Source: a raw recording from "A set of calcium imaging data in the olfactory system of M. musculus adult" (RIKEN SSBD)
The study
Two-photon calcium imaging in living adult mice, at several stages of the olfactory system, to compare activity during nasal airflow and during odors at several dilutions.

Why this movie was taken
It is one recording of many, a blank (no odor, inferred from the file name) trial in a concentration series with butyric acid and 'Hex' (hexanoic acid or hexanal). The mouse is tracheotomized and artificially sniffed, one cycle per 0.6 s (inferred). GCaMP3 (brighter when calcium rises) reports mitral/tufted cells of the olfactory bulb, probably their dendrites in glomeruli (inferred). Both panels show the same 509 x 24 µm strip, 0.66 µm per pixel, enlarged 3x. Top: fluorescence in gray, lightly smoothed. Bottom: dF/F against the mean of 48-53 s, 4 µm blur: black no change, red +30%, yellow +80%, white +150% or more, blue -25%, cyan -50%. 207 frames, 0.106 s apart, each the mean of 3 scans, cover 48.0-69.8 s of a 73 s recording. Stimulus and sniff times are not recorded; odor onset in the series' odor trials is inferred at about 55 s. There is no motion or bleaching correction, so shifts or drift can mimic signal changes. It may be uneventful.

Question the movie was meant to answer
Without odor, does fluorescence in the strip change during artificial sniffing, and if so when and where?

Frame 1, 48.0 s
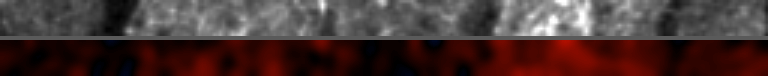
The strip probably crosses several glomeruli of the olfactory bulb, the neuropil balls where axons of sensory neurons sharing one odorant receptor contact the apical tufts of mitral and tufted cells. GCaMP3 in those tufts brightens when glutamate from the axons, or the cells' own spikes, let calcium in, while periglomerular and short-axon cells restrain the drive. Textured neuropil is broken by dark gaps that are probably blood vessels or unlabelled tissue between glomeruli.

In other work, many olfactory sensory neurons respond to airflow pressure as well as to odor, so a sniff alone can drive some glomeruli [PMC7378796, PMC13116878]. Here the tracheotomy separates nasal airflow from breathing, and the blank trial asks what airflow does without added odorant. At one sniff per 0.6 s, each cycle spans about six frames.

The system is already uneven: the brightest domain and the neuropil beside it sit about 10-12% above their own 48-53 s mean, the far part of the wide domain about half that, and the rest only 2-6%, while the darkest gap stays near zero. Calcium may therefore be high in these tufts, perhaps at the crest of a sniff-locked cycle. One frame cannot separate this from slower spontaneous activity, drift or a small tissue shift; recurrence at the sniff interval would favor airflow drive.

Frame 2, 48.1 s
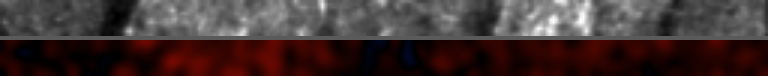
The brightest glomerular domain and the neuropil beside it lose more than half of their elevation within one 0.1 s step, from about 10-12% above their mean to about 4%, and their raw fluorescence dims too. The wide domain across the dark gap does not fall with them; its far part rises a little, from about 6 to 8%, so the strip is not simply dimming as a whole.

Falling calcium in the tufts, as pumps and exchangers clear it after a sniff, would lower GCaMP3 fluorescence. GCaMP3 is a slow reporter, but in beating heart cells its signal decayed in about 0.2 s [PMC4630588], so calcium clearance could account for much of this drop if the tufts' drive has just ended. A slight shift in tissue position or focus, or noise, could add to a single step, which slightly weakens the earlier suggestion of a sniff-locked crest. Glomeruli can also follow different sniff phases, but only repetition about every six frames would show that here.

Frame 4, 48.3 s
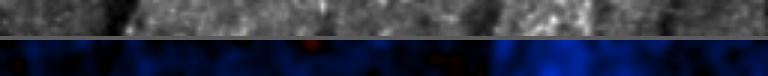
The mitral/tufted tufts keep dimming, and the fall is now shared across most of the strip. The brightest glomerular domain and its neighbouring neuropil go first, dipping below their own mean by 48.2 s and reaching roughly 8-11% below it by 48.3 s. The wide domain across the dark gap still holds some elevation when they cross, then slips slightly below its mean about one frame later.

A decline continuing over successive frames, staggered between domains, is harder to blame on noise and fits calcium being cleared as excitatory drive wanes, perhaps between sniffs. This partly restores the sniff-locked reading that the last note weakened. The domains could differ in sniff phase, input strength or local inhibition. Tissue landmarks keep their places, which argues against a large sideways shift, but a slight focus change could still dim much of the strip. A rebound in the same order within the next few frames would favour airflow drive.

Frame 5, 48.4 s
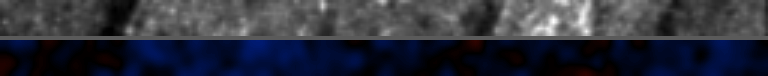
Calcium probably climbs again in the mitral/tufted tufts of the brightest glomerular domain and the neuropil touching it, the first to fall and now the first to recover. Their dF/F rises from roughly 8-10% below the mean to about zero in one frame, and the raw neuropil brightens with it, so these two neighbours still move together. The far part of the wide domain does the opposite, sinking a little further to about 5% below its mean. The dimmer neuropil beyond the next dark gap also stays about 4% low.

This lead is what staggered sniff-locked input would produce: fresh glutamate from sensory axons reaching one part of the strip while drive to others is still waning. A trough about 0.3 s after the high start also suits a 0.6 s cycle, but one rebound is not a rhythm. GCaMP3 can rise faster than it decays, yet small focus changes from breathing or heartbeat remain possible. A return to elevation near 48.6 s would strengthen the airflow reading.

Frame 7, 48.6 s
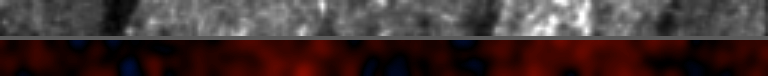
Calcium returns to the mitral/tufted tufts in the order in which it left them, as airflow-driven input would predict. The brightest glomerular domain and its neighbouring neuropil rise together to about 8-11% above their means by 48.5 s, while the far part of the wide domain is still at or slightly below its own. One frame later that far part climbs to about 5%, most strongly toward the middle of the strip (near 9%), as the brightest domain already begins to ease. The wide domain's nearer part rises only about 2%.

The elevation expected near 48.6 s has arrived, about one sniff after the first, which strengthens sniff-locked drive: sensory axons probably release glutamate at slightly different phases across glomeruli. One cycle remains thin evidence. A rise of about 10% within a frame is fast but possible for GCaMP3, whose rise takes some 0.06 s in beating heart cells [PMC4630588]; a rhythmic, tilted focus shift could still contribute.

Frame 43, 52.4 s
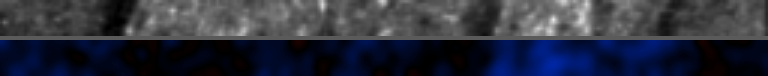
Calcium in the mitral/tufted tufts still cycles about 3.8 s later at much the same strength, so the strip has changed phase but not state. The latest cycle repeats the earlier sequence. The brightest glomerular domain bottoms about 12% below its mean at 51.9 s, peaks about 10% above it at 52.1 s, and is 10% low again by 52.4 s. The far part of the wide domain lags by roughly a frame, still low at 52.0 s, raised by about 5% at 52.2 s and still raised at 52.3 s as the brightest sinks.

The brightest domain's peaks at 48.5 and 52.1 s are about 3.6 s apart, a whole number of 0.6 s sniffs. This answers the worry about thin evidence and fits airflow exciting sensory axons without added odor, with domain-specific delays from input timing or local inhibition. Each fall takes longer than the rise before it, as GCaMP3 kinetics would predict, though focus movement locked to the sniff pump could add to the swings.

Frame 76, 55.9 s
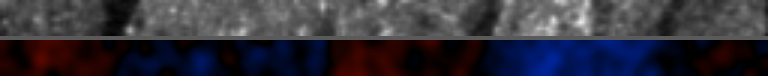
The sniff-timed calcium cycle persists, but its level has now diverged between glomeruli. The tufts of the brightest domain fall to about 14% below their mean at 55.5 s and recover only to about 2% above at 55.7 s, instead of the earlier 10%; the neuropil touching it drops likewise. What I called one wide domain probably holds at least two glomeruli. Its far part stays at or below its mean, about 10% low at 55.6 s, while the part nearer the brightest domain climbs to about 8% above by 55.8 s, its highest so far, with a sharp border at a narrow dark seam. The strip's far-end neuropil beyond that far part rises too, to about 5%.

Opposite shifts that respect glomerular borders argue against uniform bleaching or dimming, and landmarks do not move. They begin about half a second after the time at which odor responses start in the odor recordings of this strip, near 55 s. A blank-valve switch could therefore have altered airflow or carried trace odor, exciting some tufts while local inhibition lowered others; chance fluctuation or focus drift remains possible. Persistence over further cycles would favour a lasting change.

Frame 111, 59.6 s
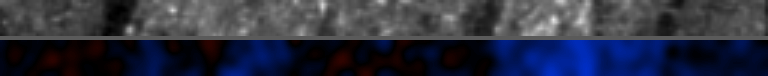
The divergence has lasted for most of this interval, about six sniffs, rather than passing in one cycle, and only now begins to ease. From 55.9 to about 58.5 s the far part of the wide domain cycles around a level 5-7% below its mean, its crests rarely reaching zero, and the brightest domain and its neighbour stay similarly lowered. The wide domain's nearer part meanwhile rides about 2-3% above its mean. Cycles with the far part reaching only 1% at 58.8 s and then 5% at 59.4 s mark a partial recovery, although it still drops 8% between them.

Tufts of the brightest domain still lead, but swing between about 3% above and 14% below their mean, roughly a fifth less than before. Opposite level shifts held for seconds within glomerular borders suggest a circuit response: weak excitation of some glomeruli, with lateral or local inhibition of others, such as a valve-related airflow change or trace odor might cause. A general state change is less likely, since glomeruli differ in sign.

A single fixed spot in the far-end neuropil brightens abruptly at 58.6 s and fades over about a second through the sniff cycles, as an isolated calcium transient in one cell or dendrite would.

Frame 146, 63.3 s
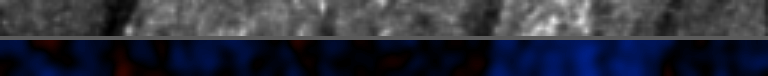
The lowered glomeruli are released and some overshoot, the largest slow change in this interval. The far part of the wide domain dips again, about 10% low at 60.2-60.4 s while the nearer part and the far-end neuropil peak 5-6% high, then climbs over the next sniffs. Its crests reach about 11% at 61.9 s and 13-14% at 62.4 and 63.0 s, its highest of the movie so far, and the nearer part falls back to its usual 3-4%. Ending of inhibition, with a rebound, would fit; a slow rise in excitability is also possible.

The brightest domain regains its original crests, about 10% above its mean at 62.3 and 62.9 s against 3% at 59.3 s. A full recovery makes bleaching an unlikely cause of the earlier drop. The 62.9 s peak again falls 3.6 s, or six sniffs, after the 59.3 s one, so timing has held while level wandered.

Neuropil past the second dark gap also overshoots to 8-9%, and stays raised at 63.1 s as the brightest domain crosses zero. Lagging tissue on both sides of the leader is hard to explain by a simple tilt in focus and favours glomerulus-specific input timing, though focus movement could still enlarge the swings.

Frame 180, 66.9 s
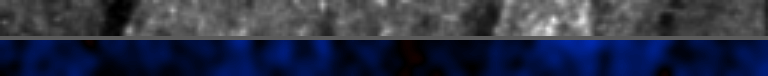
The glomeruli still follow the sniff in the same order, while the overshoot fades and no new response appears. The far part of the wide domain settles from crests of about 13% at 63.0 s to about 6% by 66.6 s, near its early level. Tufts of the brightest domain climb from about 13% below their mean at 66.3 s to 7% above at 66.5 s, six sniffs after the 62.9 s peak, so their crests have slipped slightly from 10%. The far part peaks one frame later.

The decay of the overshoot over a few seconds suits a rebound relaxing to the ongoing airflow-driven balance. The wide domain's nearer part keeps the weak swing it has had all along, only about 3% either way, although it lies between two more strongly modulated domains. A simple focus tilt would not readily spare the middle, so its tufts probably receive weaker airflow drive or stronger local inhibition. The deepest dips fall at the brightest domain's sharp edge, but tissue landmarks shift sideways by only about 0.04 µm with each sniff, too little to create them; a small focus change is harder to exclude.

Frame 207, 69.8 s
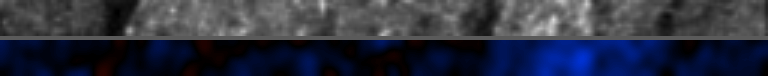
The mitral/tufted tufts end the movie still cycling with the sniff, so airflow without added odor probably drives these glomeruli repeatedly throughout. The brightest domain bottoms about 15% below its mean at 69.3 s and peaks at 69.5 s, five sniffs after 66.5 s. The wide domain's far part again lags by about a frame, lowest at 69.4 s and about 6% above its mean at 69.6 s, while its nearer part barely swings.

The brightest domain now peaks only about 3% above its mean, against 7% at 66.5 s. Its crests and troughs, and those of the neuropil touching it, slide down together while the wide domain holds its level, so this is local, perhaps slow inhibition, changing excitability or focus drift.

On average its rise takes about 0.24 s and its fall 0.36 s, the asymmetry expected of a calcium reporter. In hexanoic-type odor recordings of the same strip its sniff swing shrinks from nearly 20% to about 5% during odor, although the inferred sniffing continues. Movement alone should not vanish with odor, so most of the swing is probably calcium, with a smaller movement contribution still possible.

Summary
In an olfactory glomerulus, sensory axons excite mitral and tufted tufts, while local interneurons restrain them. GCaMP3 reports the resulting tuft calcium, and here it cycled throughout without added odor. The brightest domain (probably one glomerulus) rises and falls every 0.60 s from 48.0 to 69.8 s, matching the inferred sniff. It led: the far part of the wide domain followed by about 0.09 s and other neuropil by 0.03-0.06 s, while the neuropil touching the leader moved with it.

The rhythm held while the level shifted. From about 55.5 to 60.5 s the brightest domain, its neighbour and the wide domain's far part sank by roughly 6%, while the wide domain's nearer part rose by 2-3%. The sunken domains then recovered, and the far part overshot, with crests of 11-14% at 61.9-63.0 s before settling. The brightest domain's crests regained 10% at 62.3-62.9 s, then slid to 3% by 69.5 s. Airflow probably drives the cycle. Its slower fall than rise, and its near-loss during hexanoic-type odor in recordings of the same strip, favour calcium over tissue movement.

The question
Largely answered. Fluorescence does change without odor. Most of the strip swings at the sniff interval from the first frames to the last, peak to trough about 20% in the brightest domain, 16% in the neuropil touching it, 12% in the wide domain's far part, 9% beyond the second dark gap and only 5% in the wide domain's nearer part and the far-end neuropil. A second, slower change runs from about 55.5 to 60.5 s, up in some glomeruli and down in others, followed by a rebound near 62-63 s. It is small: odor recordings of this strip reach 60-100% from about 55.0 s. Without a sniff or valve record, the movie cannot prove that airflow causes the rhythm or a valve the slow change, and focus movement was not measured directly.

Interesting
1. Domains peak in a fixed order, with the wide domain's far part about 0.09 s behind the leader in every part of the movie. Sensory input or inhibition may give each glomerulus its own sniff phase; mitral and tufted cells also lock to different phases in other work [PMC7378796]. Sure of the lag, less of its cause. Test: faster imaging with recorded airflow and a calcium-insensitive red marker; a neural lag should persist after movement is removed.

2. The blank carries a weak, five-second, odor-timed shift of opposite sign in neighbouring glomeruli. The glomeruli that rise are also excited by odor in the butyric acid and hexanoic-type recordings, and the shift's map resembles the butyric acid responses more than the hexanoic-type ones, but the far part that sinks here is excited there. Trace odor or a valve-related airflow change with lateral inhibition could explain it; a chance fluctuation is possible in one trial. Fairly sure of the shift, unsure of its cause. Test: repeat blanks with and without valve switching through clean tubing, with flow measured, then block local inhibition.

3. The wide domain's nearer part swings about half as much as its far part throughout and moves the opposite way at 55.8-60.4 s. It is probably a separate glomerulus with weaker airflow input or stronger inhibition. Fairly sure that they differ. Test: map glomerular borders in a z-stack, then vary flow rate and stop nasal flow.

